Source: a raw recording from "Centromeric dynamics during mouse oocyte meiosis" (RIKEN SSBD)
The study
Confocal time-lapses of mouse oocytes in meiosis, covering SUMO, PIAS ligases (which attach SUMO), Sgo2 and PP2A at centromeres, and centromeric cohesion. Rec8 is the meiotic cohesin subunit that separase cuts; CENP-C is a kinetochore protein.

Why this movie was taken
It is one of several repeats in which dominant-negative PIAS is tethered to kinetochores through a Rec8 fragment. Here the fragment is, by its name, non-cleavable; companion movies use a cleavable one. Left: fluorescence, maximum projection of 10 planes 2.6 µm apart. Green is mNeonGreen on the fusion, magenta H2B-mCherry (chromosomes). Right: transmitted light, middle plane only. 161 frames, about 5.86 min apart, 0 to 937.1 min from the first frame; the stage at the start is not recorded. 0.119 µm per pixel, field about 30 µm, so only part of the oocyte is seen. Projection hides depth. Contrast is fixed, bleaching uncorrected, and images are smoothed. Whole-field jumps are probably re-centring. Two frames are missing (black), and the last usable frame shows no recognisable cell, so content may be lost before the end.

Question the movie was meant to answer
With the non-cleavable linker, where is the green fusion over time, and how do the chromosomes behave?

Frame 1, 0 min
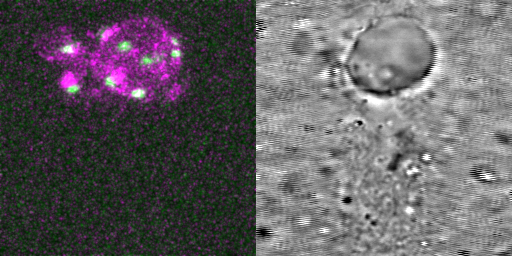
A mouse oocyte enters meiosis with 20 bivalents, each a pair of homologous chromosomes held together by crossovers and Rec8 cohesin. At anaphase I, separase cuts Rec8 along the arms and homologs part, while Sgo2 and PP2A protect cohesin near the centromeres, so sister chromatids stay joined until meiosis II. The fusion should bind kinetochores through its CENP-C part, carrying dominant-negative PIAS to interfere with local SUMO attachment. A cleavable Rec8 linker should let separase release the PIAS part at anaphase I. The non-cleavable linker, inferred from the file name, should hold it there, testing whether blocking PIAS at kinetochores beyond that point alters cohesion or segregation.

The oocyte now appears to be in late prophase I, before chromosomes have individualised. H2B-labelled chromatin surrounds a smooth sphere about 10 µm across, with more patches beside it. A mouse germinal vesicle is usually over 20 µm wide, so this sphere is probably the nucleolus, and the chromatin shell resembles the surrounded-nucleolus state of fully grown oocytes. The fusion sits in roughly eight foci on or beside chromatin, far fewer than 40 centromeres, consistent with centromeres clustered in chromocentres, though projection can also merge foci. No nuclear envelope is clearly visible, so breakdown may be near or already under way.

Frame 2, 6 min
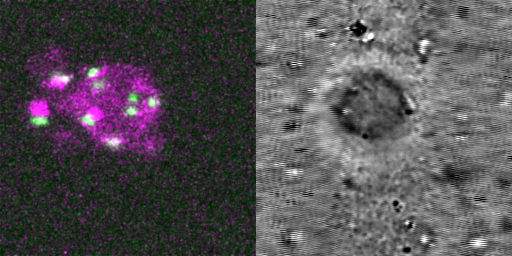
The chromatin and its centromere clusters have mostly kept their layout, so the chromosomes have not yet individualised. Allowing for the re-centring, most foci can be matched across the interval, and the set has turned by roughly 10°. That suggests the nucleus, or the whole oocyte, rotated as a unit; a few foci over the nucleolus also moved relative to one another, which tilt under projection or local chromatin movement could explain.

The fusion remains in about eight or nine foci, several against the edge of dense H2B-labelled patches. This fits binding at centromeres beside compact pericentromeric heterochromatin, with clusters still largely unresolved.

The nucleolus has lost its sharp, refractile edge and now looks smaller and grainier. Nucleoli disassemble around germinal vesicle breakdown in mouse oocytes, so this may be the start of that, but the single transmitted-light plane may have shifted. The H2B shell is still about as wide as before, so disassembly is not established.

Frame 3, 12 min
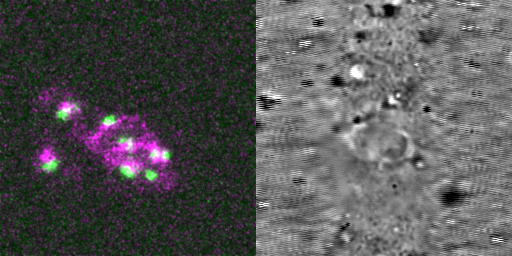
The chromatin is now collapsing inward and condensing as the nucleolus breaks down, which strengthens the earlier suspicion. The H2B shell, until now a diffuse haze over a sphere, has narrowed and become a patchier, strand-like meshwork with darker gaps; the area it covers has fallen by about a third, from roughly 150 to 105 µm². In transmitted light, the nucleolus is now a pale, irregular body of about 7 by 5 µm, shrinking but not yet gone. That plane could again miss its centre, but the projected H2B shell has shrunk too, so focus alone is a poor explanation. Together these changes fit germinal vesicle breakdown, when CDK1 activity normally drives condensation and nucleolar disassembly, although no envelope rupture is visible here.

The fusion stays in eight or nine compact foci beside dense chromatin, so centromere clusters remain unresolved and individual bivalents cannot yet be counted. The summed signal of the foci is already about 40% above its level at the start, so more fusion may be reaching the centromeres. The foci have shifted relative to one another, including the two outlying patches, so simple rotation in the image plane no longer accounts for their movement. Local rearrangement during condensation is likely, though tilting may contribute.

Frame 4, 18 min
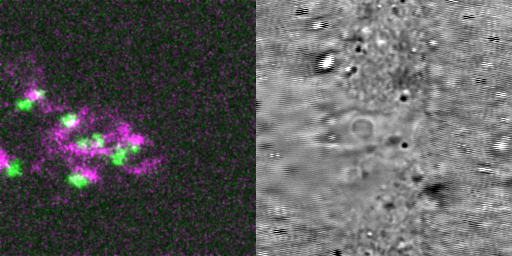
The chromatin no longer holds together as a shell and is resolving into separate condensed masses, as expected around germinal vesicle breakdown. H2B-labelled strands and clumps now have clear gaps between them, and after its earlier contraction the chromatin is starting to spread again. Beyond the shared shift of the whole set, a lower clump and its fusion focus appear to have moved nearly 2 µm away from the central strand.

The centromeres are meanwhile gathering more fusion. The foci are larger and stronger, and their summed signal has roughly doubled since the start, an underestimate because the brightest parts are saturated and one patch is leaving the field. Envelope breakdown would let fusion made in the cytoplasm reach kinetochores, and other oocytes in this dataset, carrying either linker, also load it steeply as the nucleolus dissolves; a shift of clusters in depth could add to the effect.

Only a ring about 2.5–3 µm wide lies near the chromatin in transmitted light. It is probably a nucleolar remnant, but could also be a vesicle or a change of plane.

The fusion still marks about nine foci beside dense chromatin. The central, two-lobed focus now appears as two, suggesting that a centromere cluster is beginning to separate, though tilt could contribute.

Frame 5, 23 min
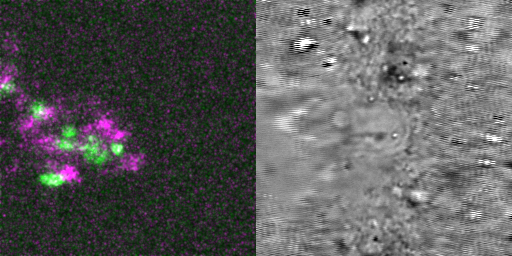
The centromere clusters are loosening as the chromatin continues to separate into condensed masses. Allowing for a shared shift of about 3 µm, probably re-centring, one compact fusion focus has become a fainter, grainy patch about 3.5 µm across. Its centromeres are probably being pulled apart as chromosomes individualise, though a tilt could also bring stacked foci into view.

The masses are also moving apart: the fusion foci on either side of the central chromatin are now about 10 µm apart instead of 8, and the lower focus has moved away from them and lengthened. After envelope breakdown, early microtubules and actin can move chromosomes; neither is labelled here. The fusion still sits in dense patches beside H2B-labelled chromatin, as expected if it stays at centromeres.

The pale ring may persist as a smaller body, about 1.7 µm wide, which fits a dissolving nucleolar remnant if it is the same object. At least two foci seen earlier at the field's edge are now outside it, so falling counts do not mean lost fusion.

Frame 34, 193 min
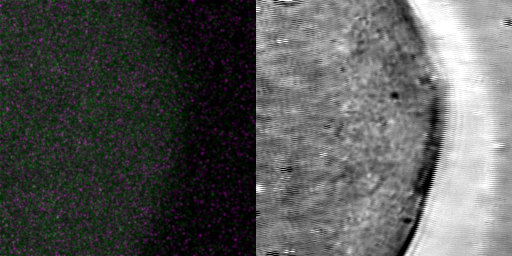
The chromosomes pass through early prometaphase I in this interval and then leave the imaged volume. By 35–41 min the condensed chromatin has opened into an arc or ring about 6 µm across around a darker centre, with most of that group's fusion patches along its inner face. Centromeres probably face a shared core; in mouse oocytes, kinetochores at this stage are surrounded by randomly oriented microtubules (PMC12214816), unlabelled here. A smooth, granule-poor zone lies around the chromosomes, probably the former nuclear region.

From about 47 min the arc breaks up and the masses spread apart. By 64–70 min the centromere patches have given way to foci about 1–1.5 µm wide, so clusters are resolving towards individual centromeres. One H2B mass sits nearly 9 µm from the rest with no visible fusion focus; its centromeres may be too faint or out of the imaged depth, and the movie cannot say which.

The last chromatin and fusion focus are at the field's edge at 100 min, and none remain by 105 min. The cell surface then moves inward from the opposite side of the field in the same direction, so the oocyte slid out of view and the fusion was not shed from centromeres. By 193 min only granular cytoplasm, a smooth cortex and a pale band about 6 µm thick outside it, probably perivitelline space plus an optical halo, are seen. The faint haze in both channels ends at the cell edge, consistent with unbound protein or autofluorescence. No bulge or polar body appears here.

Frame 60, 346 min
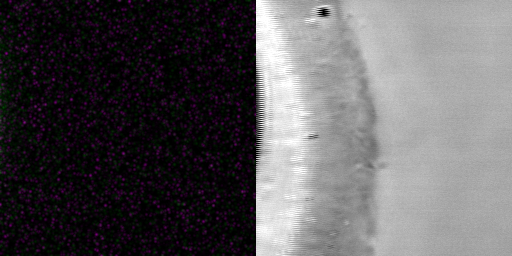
The oocyte has now almost entirely left the field, so this interval says nothing about the bivalents or whether the fusion stays at centromeres. The cell surface has slid about 21 µm since 193 min, roughly 0.14 µm per minute. The zona pellucida, a grey layer 8–9 µm thick with an irregular outer face, lies beyond a pale band that is probably perivitelline space plus an optical halo. Its outer boundary moved the same way and stayed about 13 µm from the cell surface, so the whole oocyte left the view, through drift or faulty re-centring, rather than shrinking inside its coat.

The diffuse fusion-channel haze stays at an even level inside the cell and retreats with its edge, leaving only a very faint trace along the remaining sliver. That fits a cytoplasmic pool or autofluorescence; its loss from view is not evidence of degradation.

No polar body is seen along this short stretch. Control mouse oocytes at this stage are usually in late prometaphase or metaphase I, but here that remains a guess.

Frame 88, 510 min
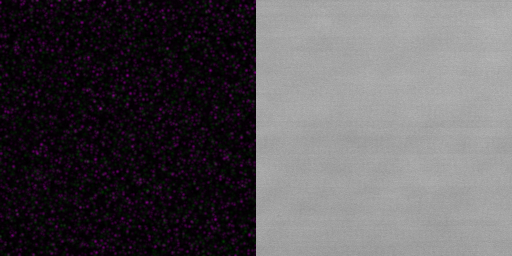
The oocyte and its zona pellucida have now left the field completely, leaving only featureless medium in transmitted light and detector noise in both fluorescence channels. The cell surface passed out of view just after 346 min and the zona followed, last seen at about 416 min, so the coat trailed the cell out along the same path. The missing fusion and H2B signals therefore say nothing about kinetochore binding, linker cleavage or chromosome loss, and the cell's disappearance is not evidence that it died. The cytoplasmic haze went with the cell, which supports a cytoplasmic source, either unbound fusion or autofluorescence.

The timing makes this gap costly. If envelope breakdown occurred near the start, the oocyte would now be about 8 hours past it, when control mouse oocytes are often nearing or entering anaphase I. That is when separase would normally cut arm Rec8 and would test whether the non-cleavable linker keeps PIAS at kinetochores. Whether this oocyte has divided or arrested cannot be told.

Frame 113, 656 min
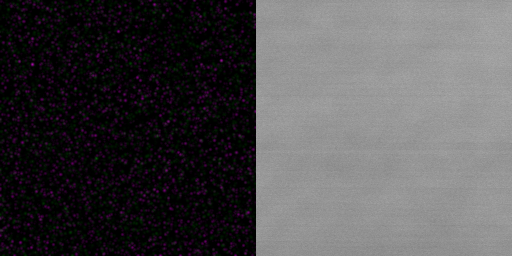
The oocyte is still outside the field, so its meiotic progress from 510 to 656 min cannot be read. Transmitted light shows only medium, with no cortex or zona pellucida. The scattered specks in the fusion and H2B channels do not persist from one time point to the next, so they are detector noise rather than kinetochores or chromosome fragments.

If envelope breakdown came near the start, the oocyte would now be almost 11 hours past it. By then, control mouse oocytes have usually completed anaphase I, extruded a first polar body and are forming or holding a metaphase II spindle. This is when fusion retained on kinetochores could be compared with the cleavable version. Whether these homologs separated, whether sister centromeres stayed joined and whether the linker resisted separase all remain unknown; the blank field supports neither arrest nor normal division.

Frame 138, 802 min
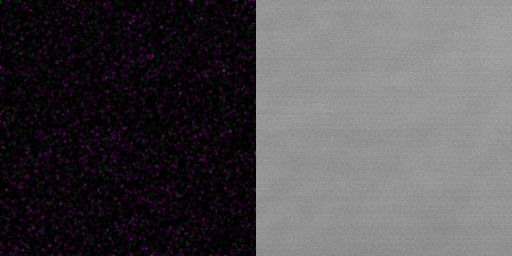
The oocyte remains outside the imaged volume, so its state between 656 and 802 min is unknown. Transmitted light shows no cortex, zona pellucida or polar body. The specks in the fusion and H2B channels change position at random from one time point to the next, as detector noise does, whereas kinetochores or chromosomes would persist.

If envelope breakdown came near the start, a control mouse oocyte would by now usually be arrested in metaphase II, with APC/C inhibited by Emi2 and sister chromatids joined only by protected centromeric cohesin. That is when single chromatids would reveal premature cohesion loss, and retained fusion would show that the linker had survived separase. Neither can be tested here. Fusion foci beside chromatin were last seen at about 100 min, in early prometaphase and hours before any expected anaphase I, so they support early binding at centromeres but not its persistence.

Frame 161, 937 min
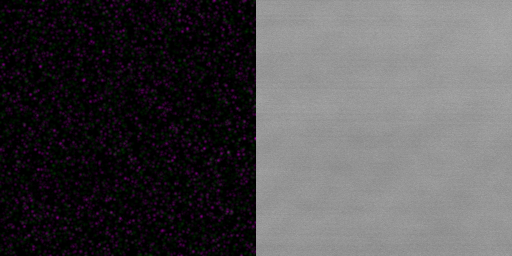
The oocyte never returns to the imaged volume, so the movie ends without showing how its chromosomes fared. At 937 min transmitted light still shows only medium, and the fusion and H2B channels contain specks that are reshuffled every six minutes, as detector noise would be. A brighter H2B-channel point at 808 and 814 min lies in a different place each time, with no cell around it, so it is more likely debris or noise than a chromosome. The cell's survival, arrest or division cannot be judged.

What this oocyte does show is early. From 0 to 18 min the fusion sat in clusters beside condensing chromatin and its signal there roughly doubled, probably around envelope breakdown. The clusters loosened from 23 min, lined an arc of chromatin by 41 min, and broke into smaller foci by 64–70 min. The last of them left the field at about 100 min. That fits recruitment to centromeres and the start of prometaphase I, although no independent kinetochore marker confirms it.

Whether the non-cleavable linker kept dominant-negative PIAS at kinetochores through anaphase I, and whether it disturbed cohesion, must come from repeats that stayed in view.

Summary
A mouse oocyte enters meiosis I by breaking down its nucleus and condensing 20 bivalents. Rec8 cohesin helps hold homologs and sister chromatids together; separase later cuts arm Rec8, while Sgo2 and PP2A protect it near centromeres.

At 0 min, H2B-labelled chromatin wrapped a nucleolus about 10 µm wide, and the fusion sat in eight or nine foci, far fewer than 40 centromeres, so they were probably clustered. The nucleolus lost its sharp edge by 6 min, measured about 7 by 5 µm at 12 min, and left at most a ring of 2.5–3 µm at 18 min. The chromatin contracted by about a third at 12 min, then separated into masses, while the fusion signal in the foci roughly doubled. This is probably germinal vesicle breakdown, though no envelope rupture was seen.

At 23 min one compact fusion focus had loosened into a patch. By 35–41 min chromatin formed an arc about 6 µm across with fusion along its inner face, and by 64–70 min the masses had spread and the foci were about 1–1.5 µm wide. This fits early prometaphase I.

The oocyte then slid out of the field: the last chromosome was seen at about 100 min, the cell surface left just after 346 min, and the zona was last seen at about 416 min. No division was seen.

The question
This movie answers the question only partly, and only for the earliest stage. From 0 to about 100 min, wherever chromosomes were in view, the fusion stayed in foci beside H2B-labelled chromatin, consistent with centromere binding but unconfirmed by a kinetochore marker. One H2B mass at 59–82 min had no visible focus, for reasons the movie cannot show. Meanwhile the chromosomes condensed, separated into masses and spread.

The test of the non-cleavable linker comes at anaphase I, which was never seen. From 105 min there are no chromosomes in view, so later frames cannot show fusion retention, separase resistance, homolog separation or sister cohesion. Missing signal there reflects chromosomes, and later the whole cell, out of view. In two other non-cleavable oocytes of the dataset, fusion foci were still on the chromosomes after homologs parted, but those cannot stand in for this cell.

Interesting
1. The summed fusion signal roughly doubled from 0 to 18 min, and the foci became less overlapped by H2B. Envelope breakdown may let cytoplasmic fusion reach kinetochores; three companion oocytes, with either linker, also loaded it steeply as the nucleolus dissolved. Clusters may also have shifted in depth. Confidence is moderate for the rise, low for the cause. Integrated focus intensity in the unprojected planes, with a CENP-C or CREST marker, would test it.

2. Centromere clusters outlasted the nucleolus: it was at most a small ring by 18 min, yet about nine foci remained; loosening was clear at 23 min and small foci came only by 64–70 min. In surrounded-nucleolus oocytes centromeres are reported to associate with the chromatin rim (PMC11503394), so pericentromeric heterochromatin, rather than the nucleolus itself, may hold them together. Confidence is moderate for the order, low for the cause. Faster imaging with nucleolar and centromere markers, with and without nocodazole or actin inhibitors, could separate passive unclustering from pulling.

3. A faint fusion-channel haze filled the cytoplasm at a steady level from the start and ended at the cell edge, with a similar haze in the H2B channel. Unbound dominant-negative PIAS might also affect SUMO attachment away from kinetochores, but autofluorescence is possible. Confidence is low. Uninjected oocytes, and a fusion lacking the CENP-C part, would distinguish these.

